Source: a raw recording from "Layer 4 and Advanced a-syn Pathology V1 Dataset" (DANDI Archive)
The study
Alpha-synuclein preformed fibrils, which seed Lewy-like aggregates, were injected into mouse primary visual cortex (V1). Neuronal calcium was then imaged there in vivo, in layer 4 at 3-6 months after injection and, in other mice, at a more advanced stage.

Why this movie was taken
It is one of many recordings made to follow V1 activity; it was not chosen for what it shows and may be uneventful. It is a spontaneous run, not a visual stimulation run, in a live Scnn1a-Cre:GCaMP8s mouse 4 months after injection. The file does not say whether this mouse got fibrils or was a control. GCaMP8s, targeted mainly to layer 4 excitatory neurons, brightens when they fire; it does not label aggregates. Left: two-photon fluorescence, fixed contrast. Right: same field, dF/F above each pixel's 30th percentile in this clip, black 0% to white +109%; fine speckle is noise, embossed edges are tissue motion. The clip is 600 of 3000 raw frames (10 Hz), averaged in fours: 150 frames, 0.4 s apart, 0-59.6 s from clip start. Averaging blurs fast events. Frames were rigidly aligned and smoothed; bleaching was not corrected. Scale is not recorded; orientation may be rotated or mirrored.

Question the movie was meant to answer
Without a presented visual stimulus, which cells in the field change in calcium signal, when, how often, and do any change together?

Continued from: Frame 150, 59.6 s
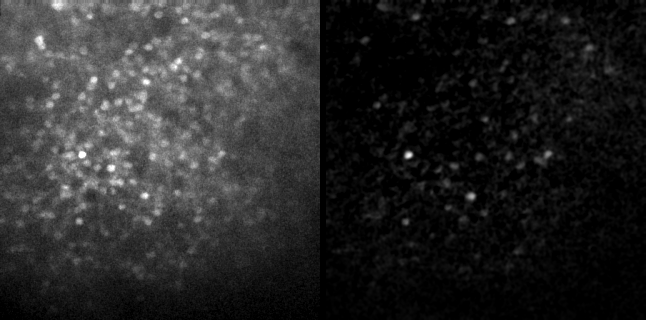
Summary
Layer 4 excitatory neurons in V1 receive visual thalamic input and excite one another, while local inhibition restrains them. Spikes admit calcium, which GCaMP8s reports as a fast rise and slower decay. Without a presented stimulus, this network fired sparsely, and activity moved among small, changing sets of neurons. Of the 70 strongest cells, typically about eight, and at most 16, were clearly active at once. At 0.0 s about six scattered cells were active. Central neurons joined from 8.4 s; three rose nearly together at 13.6 s, followed by two neighbours at 14.4 s. By 30.8 s activity had shifted to scattered upper and left-hand cells. About nine scattered neurons rose within 0.4 s at 32.4 s, with a staggered relay running to 35.2 s, and about nine did so again at 37.6 s. Left-edge, lower and far-side neurons dominated at 46.4 s, then faded by 50.8 s as upper far-side cells built up. The clip ended with few active cells. Diffuse signal rose and fell throughout, probably mixing neuropil activity with motion or focus changes; in other work on these mice, neuropil fluorescence includes dendrites of the labelled cells (PMC6971207). No population-wide burst appeared.

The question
The movie answers much of this. It shows which cells changed and roughly when: upper cells at 0.0 and 11.2 s, central cells at 11.2 s, lower and far-side cells at 46.4 s, and at 59.6 s a central neuron that had already fired from 11.6 to 17.2 s. For frequency, about two-thirds of the 70 strongest cells had one clear episode in the minute and about a third had two or three, such as the low-left soma around 50 and 56.8 s; one minute is too short for reliable rates. Some cells did change together. At 32.4 and 37.6 s more neurons rose in one step than time-shuffled versions of the same traces usually give, and 57.2 s was borderline. The 37.6 s event came with almost no tissue shift, so it is the cleaner. The 13.6 s event was tight and local, but only three cells rose sharply, so chance remains possible. Most other overlaps were staggered. Averaging hides exact order, and shared input cannot be separated from direct coupling.

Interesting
1. One central neuron looks bright in raw fluorescence at 0.0, 30.8 and 59.6 s with almost no dF/F, yet fires strongly at 9.2 and 13.6 s. High indicator expression or raised resting calcium could explain this. I am confident of the pattern, not the cause. Lifetime calcium imaging, or a co-expressed calcium-insensitive fluorophore, could separate them.

2. The widest co-activations, at 32.4 and 37.6 s, recruited scattered cells rather than neighbours, and nearest neighbours were on average no more correlated, or anti-correlated, than shuffled traces. That suits shared thalamic input or arousal better than local spread or local alternation. My confidence is moderate for 37.6 s and lower for 32.4 s, when the tissue moved. The full recording with pupil and running measurements would test it.

3. The strong upper-left and upper cells active at 0.0 and 11.2 s are near baseline at 46.4 and 59.6 s, although one upper-left cell fires again from 54 to 58 s. Participation may drift over tens of seconds, perhaps with arousal. Bleaching is too small to explain it, as mean fluorescence fell only about 4%, but the fine texture of quiet tissue changes slightly after about 33 s, so a small focus drift could contribute. My confidence is moderate. A structural reference channel and the full recording could test this.

